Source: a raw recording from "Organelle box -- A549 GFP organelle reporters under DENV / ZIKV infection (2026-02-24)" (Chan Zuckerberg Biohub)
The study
Live A549 human lung adenocarcinoma cells, each well carrying one GFP-tagged organelle marker, were imaged in 3D every 6 h on a spinning-disk confocal in two uninfected replicate wells, a Dengue-virus well and a Zika-virus well. Filming began a few hours after virus was added to the infected wells; no dose is given.

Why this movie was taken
It is one field of an uninfected control well (B2), one of 17 control fields for this marker, for comparison with 9 Dengue and 9 Zika fields. Nobody chose it for what it shows. Left panel: GFP-tagged TOMM70, a mitochondrial outer membrane marker, as a maximum projection that may not span the cells' whole depth, shown reduced in size with gamma 0.7; the brightest parts can saturate. Right panel: label-free phase of the same field, one plane, reconstructed from brightfield. Scale 0.352 µm per pixel. There are only four frames, at 0, 6, 12 and 18 h after the first, so cells can move, divide or detach unseen between them. Contrast is fixed; bleaching, drift and focus are not corrected. Machine-predicted channels are not shown.

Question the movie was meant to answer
Without virus, what do the TOMM70 signal and the cells look like over 18 h, and does anything change?

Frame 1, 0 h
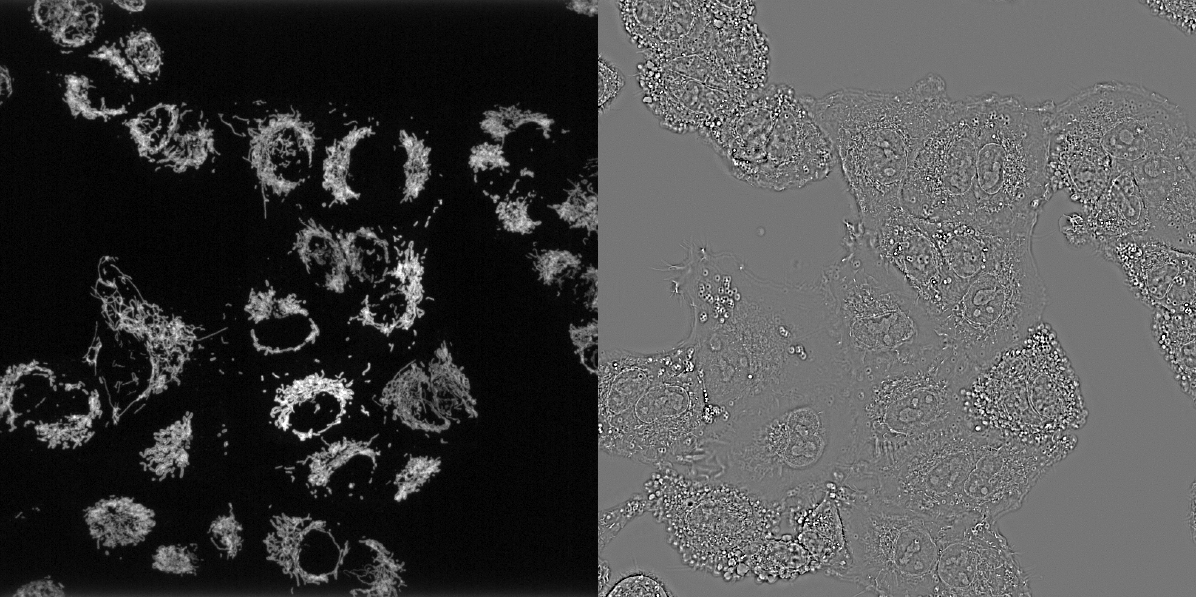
These A549 lung epithelial cells carry GFP on TOMM70, an outer-membrane receptor that takes chaperone-delivered precursor proteins for import into mitochondria, so the signal outlines the mitochondria themselves rather than their activity. Mitochondria constantly fuse, divide and travel along microtubules, balancing connected networks against fragments. In other work TOMM70 also links MAVS to antiviral signalling, and dengue and Zika have been reported to reshape mitochondria. This uninfected well shows how far the network varies without virus.

At the start the cells look viable and attached. Most mitochondria are threadlike and packed around the nuclei as rings or crescents, while the broad, thin cell margins seen in phase hold only scattered short pieces and a few long, lone tubules. One pair of crescents flanks two adjacent nuclei, either a binucleate cell or two close neighbours, probably recent sisters. TOMM70 brightness differs between cells, through expression, mitochondrial crowding or how much of the cell's depth was captured.

The population is already mixed: flat, spread cells with clear nuclei lie beside thicker cells crowded with refractile granules, possibly lipid droplets or other vesicles. Granularity and perinuclear clustering therefore occur here without added virus, and neither alone would indicate infection.

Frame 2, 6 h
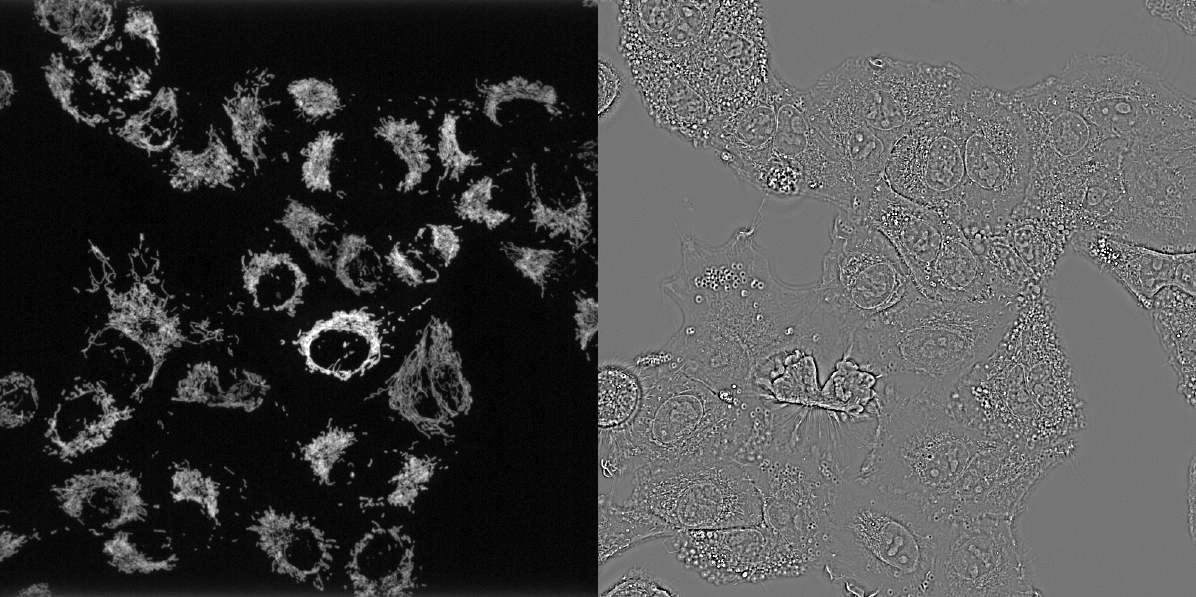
One cell was probably completing division. In the lower left, phase now shows two compact, refractile lobes meeting at a deep notch on one side, with blebbing margins and fine retraction fibres anchoring them to the substrate, as expected in late cytokinesis or early respreading. TOMM70-marked mitochondria fill both lobes and run through their shared base, so the lobes look still joined and both daughters would inherit them; one cell pulling in its margins could look similar. The flat cell lying just below at 0 h may be the parent, although its TOMM70 signal was clearly brighter. A round cell at the left edge, also held by retraction fibres, may be in mitosis, but could simply be loosening its attachment.

The rest of the population spread, and bare substrate fell from about 31% to 25% of the field. The brightest mitochondrial ring shifted about 25 µm with its nucleus, apparently one cell moving, while several granule-crowded cells at lower left look flatter, with clearer nuclei. Granularity may therefore be partly reversible, although focus affects it. In the granule-crowded mass at right, two nuclei now stand out side by side, each in its own nest of long threads, so it is a binucleate cell or two close cells. A compact, highly refractile body about 13 µm wide has appeared beside the upper-left cells, perhaps a dying cell or debris. Mitochondria remain largely perinuclear and threadlike, with no general fragmentation. The paired crescents still flank two nuclei.

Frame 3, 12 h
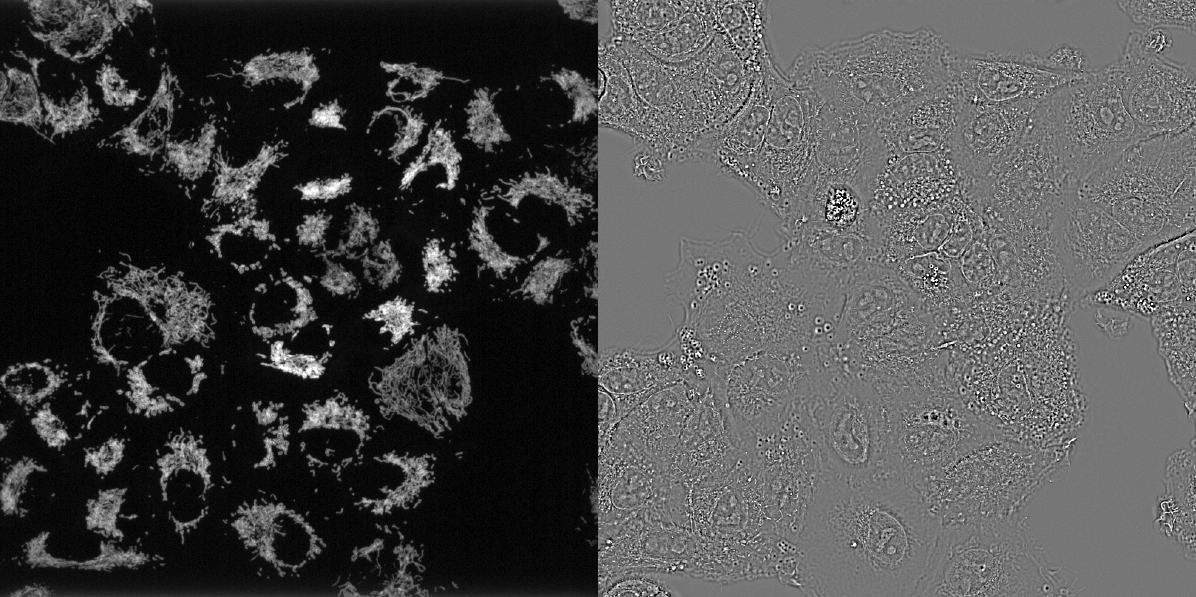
The monolayer kept growing and spreading, and bare substrate fell from about 25% to 17% of the field. The two-lobed cell and the round cell at the left edge are gone, and flat cells occupy both places, so the lobes probably respread as daughters. Fast respreading favours mitosis for the round cell, but detachment and replacement fits too. Near the centre, two dim mitochondrial clusters have become about four, with four small, tightly packed nuclei in phase. Unseen divisions are likely, three of the clusters keeping the parents' low TOMM70 level. The paired crescents have probably become two caps at opposite ends of two touching nuclei, the pair's axis turned about 90°. Each cap covers about half its former area and is brighter, as if crowding packed the mitochondria together; granules fill only one partner, which favours two cells over one binucleate cell. The former brightest ring is now a crescent beside its nucleus; a second bright cluster nearby could be a sister's or another cell's.

Some central and lower-left cells carry short, thick mitochondria, suggesting that fission outpaced fusion or the organelles swelled mildly. The shift is modest: lower-left mitochondria look about 8% thicker than at 6 h, and one central cell's were already thick at 0 h. The granule-crowded pair of nuclei at right keeps long threads, so granularity does not track fragmentation. Local differences in length therefore also arise without added virus, perhaps through cell cycle, crowding or nutrient use. The compact refractile body persists about 20 µm from its 6 h position, as a dead cell or debris might.

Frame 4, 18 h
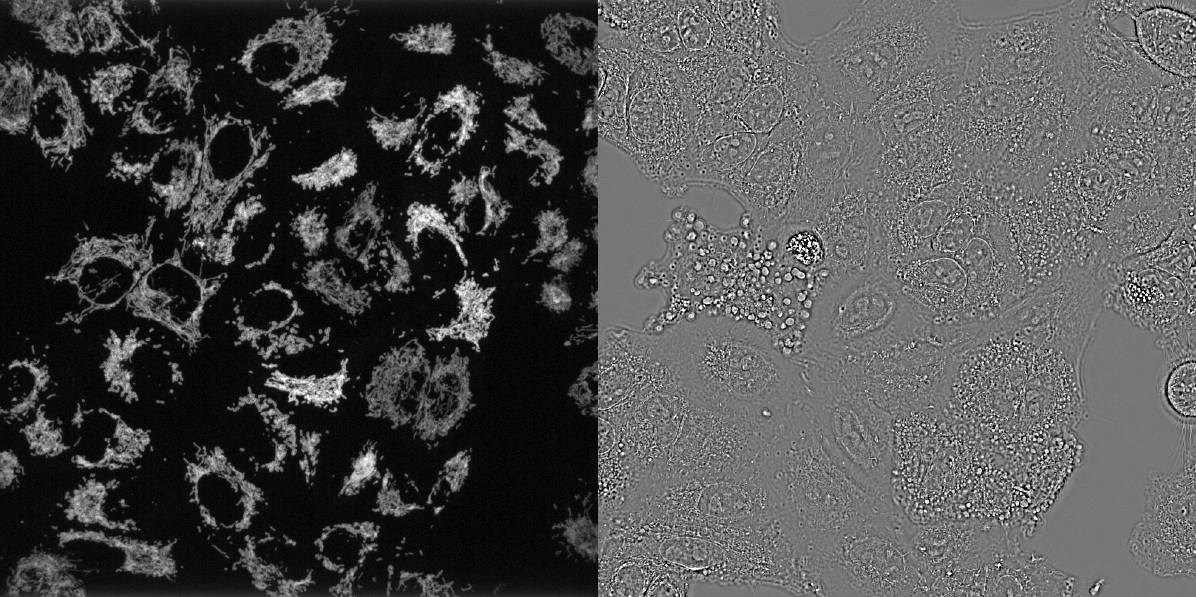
Two sites changed markedly. At the left gap, a flat cell that carried clusters of small round vesicles at 12 h has drawn in its margin and filled with larger ones, roughly 2 to 4 µm across, probably swollen endosomes, lysosomes or macropinosomes, perhaps from stress. Smaller vesicles of the earlier kind remain among them, so focus alone does not explain the change. TOMM70 there still marks long threads, now framing two nucleus-sized voids where 12 h showed one clear one, so this may be two nuclei or two cells; either way vacuolation has not fragmented the mitochondria. Below the granule-crowded pair of nuclei at right, a group of probably two or three cells has also turned densely granular, with mitochondria in three separate compact clumps. Granularity therefore can rise as well as fall. The pair itself keeps a mainly threadlike network, though with shorter, curlier threads at its rim.

Proliferation may continue: a round cell at the right edge hangs on retraction fibres, as in mitosis, and another at upper right has rounded, though its mitochondria still frame a nucleus-sized void, so it may only be loosening. The small central cells have spread, their dim mitochondria opening into looser networks, which supports recent division. The compact refractile body persists, now beside the vacuolated cell, favouring a dead cell or debris.

Bare substrate is down to about 8% of the field. Over 18 h, TOMM70 shows no population-wide loss, collapse or fragmentation; strong changes stay local, without virus.

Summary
TOMM70 sits on the mitochondrial outer membrane, where it receives proteins for import, so its GFP signal shows mitochondrial shape and position, which fusion, fission and microtubule transport keep changing. At 0 h these A549 cells left about 31% of the field bare, and their mostly threadlike mitochondria clustered around the nuclei. At 6 h one cell was probably in late cytokinesis or early respreading, with mitochondria in both lobes. By 12 h flat cells occupied that site, small, tightly packed cells had appeared near the centre, a pair of mitochondrial crescents had probably turned and packed into two bright caps, and some lower-left cells carried modestly shorter, thicker mitochondria while neighbours kept long threads. By 18 h only about 8% of the field was bare and TOMM70-marked area had grown by more than half, probably through division, spreading and cells entering the field. One rounded cell on retraction fibres suggested continuing mitosis; a second was ambiguous. One cell or pair, vesicle-bearing since 0 h, retracted and filled with larger vesicles, and a group of two or three cells became densely granular. Mitochondria remained largely perinuclear throughout.

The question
Partly answered. Without virus, TOMM70 marks perinuclear rings, crescents and networks whose brightness and thread length vary between cells in all four frames. The cells spread and filled most of the gaps (0 to 18 h), as they also did in three other uninfected fields, with division best supported by the two-lobed cell at 6 h and the packed nuclei at 12 h. No population-wide loss, collapse or fragmentation appeared: typical TOMM70 brightness fell only about 10%, and field-wide thread length and width barely changed. Shorter mitochondria, strong vacuolation and new granularity were local. Such features alone therefore cannot indicate infection. Six-hour gaps hide divisions and deaths, projection depth and focus limit shape and brightness comparisons, and one field cannot give the control range or show how infected cells differ.

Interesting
1. The granule-crowded mass at right holds two adjoining nuclei and kept a dim, mainly long-threaded network in all four frames, with shorter rim threads at 18 h. This suggests a lasting state, perhaps low fission in a binucleate cell or a close pair. The network's persistence is fairly certain, its cause unknown. Test with frequent imaging, membrane, DRP1 and cell-cycle reporters, and lipid-droplet dye for the granules.

2. The vesicle-bearing cell at the left gap vacuolated between 12 and 18 h while its mitochondria stayed long. Its vesicles may be swollen endosomes, lysosomes or macropinosomes, and its two mitochondrial voids suggest two nuclei or two cells. No comparable cell stood out in three other control fields. The vacuolation is clear, its origin a guess. Test with dextran uptake, LAMP1 and nuclear markers, plus a death dye.

3. The paired crescents became compact, brighter caps as neighbours crowded in, and some lower-left mitochondria thickened at 12 h. Crowding, cell cycle, nutrient use or light exposure could contribute. Confidence is low, because cells cannot be followed between frames. Test by measuring thread length and packing in 3D across seeding densities, with medium replacement and unilluminated controls.

